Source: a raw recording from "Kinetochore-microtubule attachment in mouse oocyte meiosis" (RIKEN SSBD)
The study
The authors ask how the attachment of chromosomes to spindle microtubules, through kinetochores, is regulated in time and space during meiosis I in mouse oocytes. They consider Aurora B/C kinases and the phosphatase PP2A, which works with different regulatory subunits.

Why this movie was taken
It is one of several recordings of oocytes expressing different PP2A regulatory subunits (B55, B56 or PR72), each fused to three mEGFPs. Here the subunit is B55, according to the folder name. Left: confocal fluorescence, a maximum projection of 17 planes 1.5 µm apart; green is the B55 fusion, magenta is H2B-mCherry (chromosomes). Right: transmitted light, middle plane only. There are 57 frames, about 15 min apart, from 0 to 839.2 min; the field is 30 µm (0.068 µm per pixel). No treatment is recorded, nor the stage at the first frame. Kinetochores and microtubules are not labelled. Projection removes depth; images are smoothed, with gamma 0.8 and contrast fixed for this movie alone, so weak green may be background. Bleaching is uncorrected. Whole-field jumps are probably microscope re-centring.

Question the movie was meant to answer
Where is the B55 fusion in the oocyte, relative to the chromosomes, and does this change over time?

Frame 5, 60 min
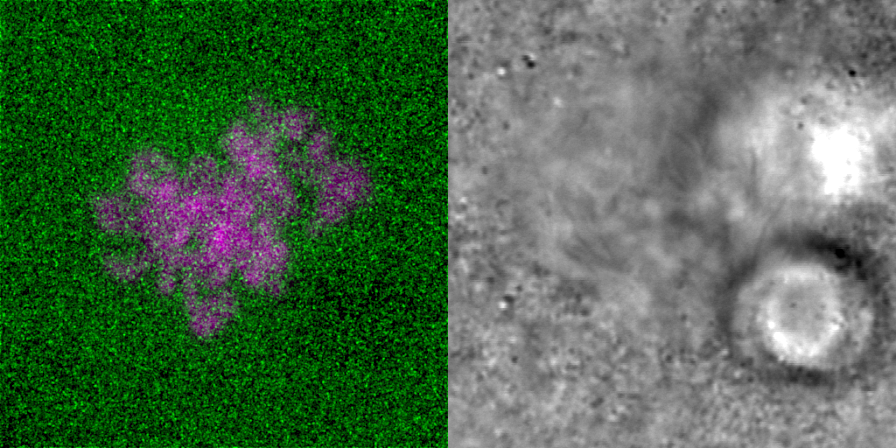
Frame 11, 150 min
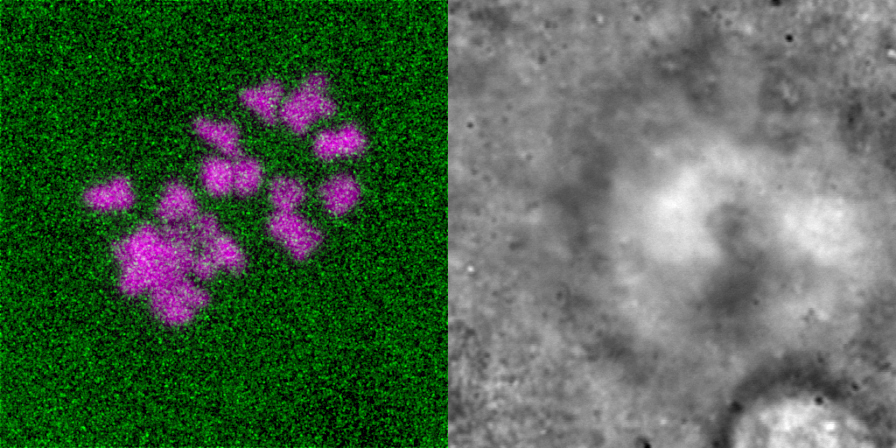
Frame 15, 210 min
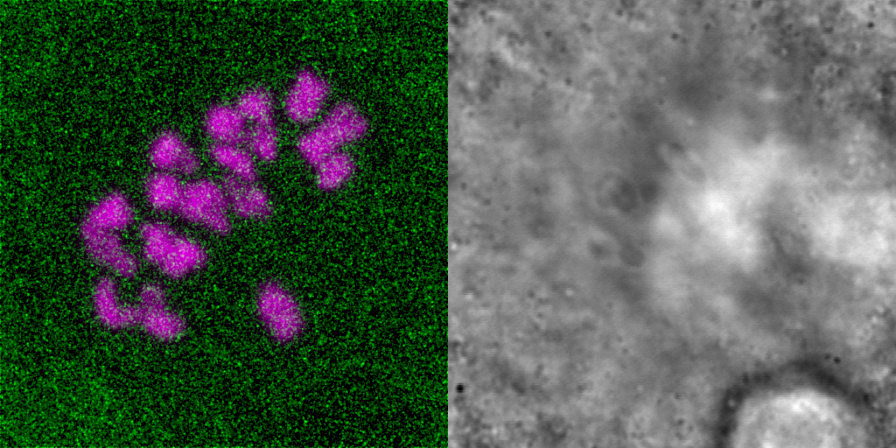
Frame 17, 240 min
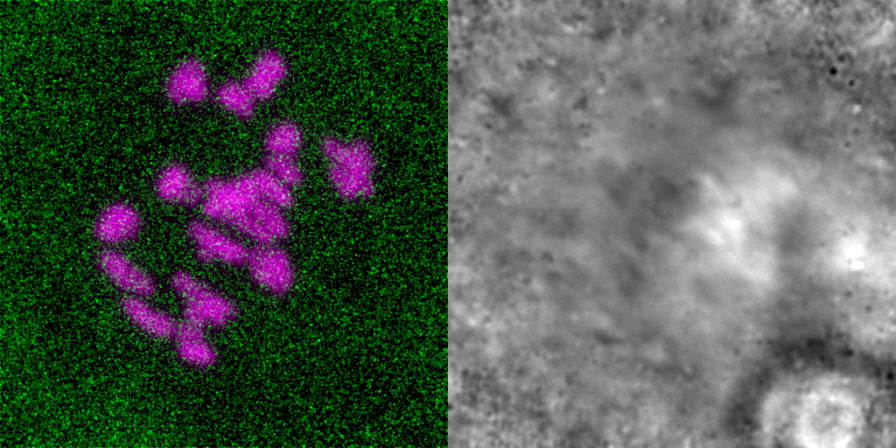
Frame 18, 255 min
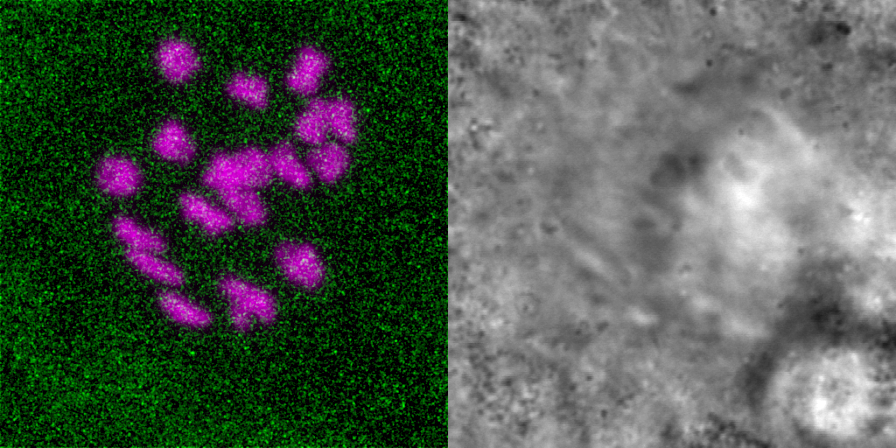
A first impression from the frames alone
Bivalents remain joined about 13 h after envelope breakdown although most become stretched and share one orientation. Seen: the envelope breaks down between 45 and 60 min, and no homologue separation or polar body appears by 839 min. Many bivalents look stretched along a common axis from about 375 min and again at 779-839 min. My notes record two other oocytes with the same fusion and imaging that entered anaphase about 7 h after breakdown, and a PR72 oocyte that was also late. Inference: shared tension without anaphase could mean a few poorly attached bivalents keep the checkpoint on, a failure of APC/C activation, or an unhealthy cell. High B55 phosphatase activity could also disturb Cdk1-dependent steps, but this movie does not test that.

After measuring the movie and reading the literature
One oocyte stays in metaphase I thirteen hours
One of three informative mouse egg cells carrying tagged B55 had not separated its paired chromosomes 13 hours after its nuclear envelope broke down, while the other two divided at about 7 hours and one cell carrying a different protein also failed, so these movies show no link to B55.

What cannot be tested comes first: there is no uninjected or mEGFP-only oocyte, no comparable fusion level, and no kinetochore, checkpoint, securin or cyclin marker. The cause of this arrest is therefore untested.

What is seen is one oocyte. Its envelope goes between 45 and 60 min and by 839 min, 13 h later, it has neither separated its bivalents nor made a polar body. Ring- and cross-shaped bivalents are still resolved near the end. H2B signal shows no lasting fall, whereas it drops by 26-48% at anaphase in three dividing oocytes. That measure is imperfect: main dips 18% for one frame in an edge-on view and recovers, and signal drifts upward late in several movies. The display is a maximum projection, which could hide separation in depth in a single frame but not the whole bivalents seen afterwards.

The orientation claim is weaker. A common axis appears at about 240-255 min, not 375, and is significant in 15 of 21 sampled frames from then on, against 0 of 6 before. At frames 38-40 it follows the spindle seen in transmitted light. But only 7/18 to 15/21 objects are elongated in frames 25-35, object length does not rise, and the signal fades as the spindle turns. Coherency is below both dividing B55 oocytes and the PR72 oocyte, though not below the dividing B56 oocyte. This is compatible with biorientation of many bivalents; it does not measure tension.

The counts decide the meaning. Two of three informative B55 oocytes divide at about 7 h, as does the one B56 oocyte. The one PR72 oocyte fails for about 14 h with better aligned bivalents. Failure thus does not track B55 in these five oocytes. PR72 is not a neutral control, and five oocytes are few, so I say only that no link is shown. A sporadic failure is favoured, about 80%; some B55 contribution about 12%.

A held checkpoint remains a possible mechanism: DNA damage arrests mouse oocytes with attachment and stretch normal. A few misaligned bivalents are a poor cause, since two oocytes with such bivalents divided. The nearest opened paper is on Mastl-null mouse oocytes, where anaphase I is late after Mad2 has gone; a B55 mutant also holds sea star oocytes with joined bivalents.

The abstract and record do not mention the event; the full paper was not readable. Metaphase I arrest is well described, and nothing new remains beyond one unexplained oocyte. Scoring raw brightness against timing with mEGFP-only controls would settle it.

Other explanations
(1) B55 expression contributes, for example at high dose, about 12%. FOR: Mastl-null mouse oocytes delay securin loss and anaphase I with Mad2 already off kinetochores; Greatwall loss in Xenopus leaves APC/C inactive. AGAINST: 2 of 3 B55 oocytes divide on time; a PR72 oocyte also fails; Mastl loss did not alter PP2A activity up to metaphase I and most Mastl-null oocytes divide. UNTESTED: dose.
(2) A mechanism within either explanation rather than a competitor: checkpoint held on by poor attachment or damage; cannot be weighed without Mad1/Mad2. FOR: DNA damage in mouse MI causes checkpoint arrest with attachment and bivalent stretch normal. AGAINST the 'few misaligned bivalents' form: B55 L20 and B56 L20 kept round or off-plate bivalents in the last frame before anaphase and divided.
(3) Anaphase missed, late plate is metaphase II: under 3%. No polar body, rings and crosses persist, no lasting fall in H2B. Separation purely along depth between frames 38 and 41 is the only route left by a projection, and the recovered bivalent shapes argue against it.
(4) Other causes, about 5%.
Common orientation as projection artefact: under 10% as the whole cause, since it is seen in well separated objects at frames 17-21; its waxing and waning is partly spindle tilt.

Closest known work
Nearest opened: PMC4662447 (whole), Mastl/PP2A in mouse oocytes: same - normal progress to metaphase I, then late anaphase; differs - genetic Mastl loss, Mad2 measured, most divide, no B55 expression.
PMC5665484 (passages), DNA-damage arrest in mouse MI: same - metaphase I arrest with attached, stretched bivalents; differs - etoposide, population data.
PMC8370769 (passages), sea star: a charge-swap B55 mutant leaves a formed MI spindle with joined bivalents; differs - species, mutant B55.
PMC13376403 (passages), Xenopus Greatwall depletion: APC/C inactive, but no bipolar spindle (abstract).
PMC5432312 (passages), mouse B55alpha knockdown: polar body rate unchanged; loss, not gain.
PMC7660922 (passages): cites checkpoint-independent metaphase I arrest of Ccnb3-null mouse oocytes.
PMC7072534 (passages): review of PP2A-B56.
PMC8282184, PMC5171862, PMC4768169, PMC8586017 (not opened, abstracts): metaphase I arrest or failed polar body after other losses.
Left as new: nothing beyond one unexplained B55-expressing oocyte.

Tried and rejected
Missed anaphase with later metaphase II: rejected by bivalent shape, absence of a polar body and no lasting H2B fall, with three dividing oocytes as controls; H2B level alone is not trusted because it drifts upward late in several movies. Repeated frames: none; at frames 38-41 the field shifts. Stretch onset at 375 min: rejected, coherency is 0.25 at 255 min. Object length as tension readout: unusable, medians overlap in all movies. My own first claim that alignment is weaker than in all dividing oocytes: withdrawn, B56 L20 is 0.22 against 0.25. Fusion brightness against timing: not possible, contrast is per movie and green changes with depth. B56 L16 and PR72 L9 not opened (limit of five).

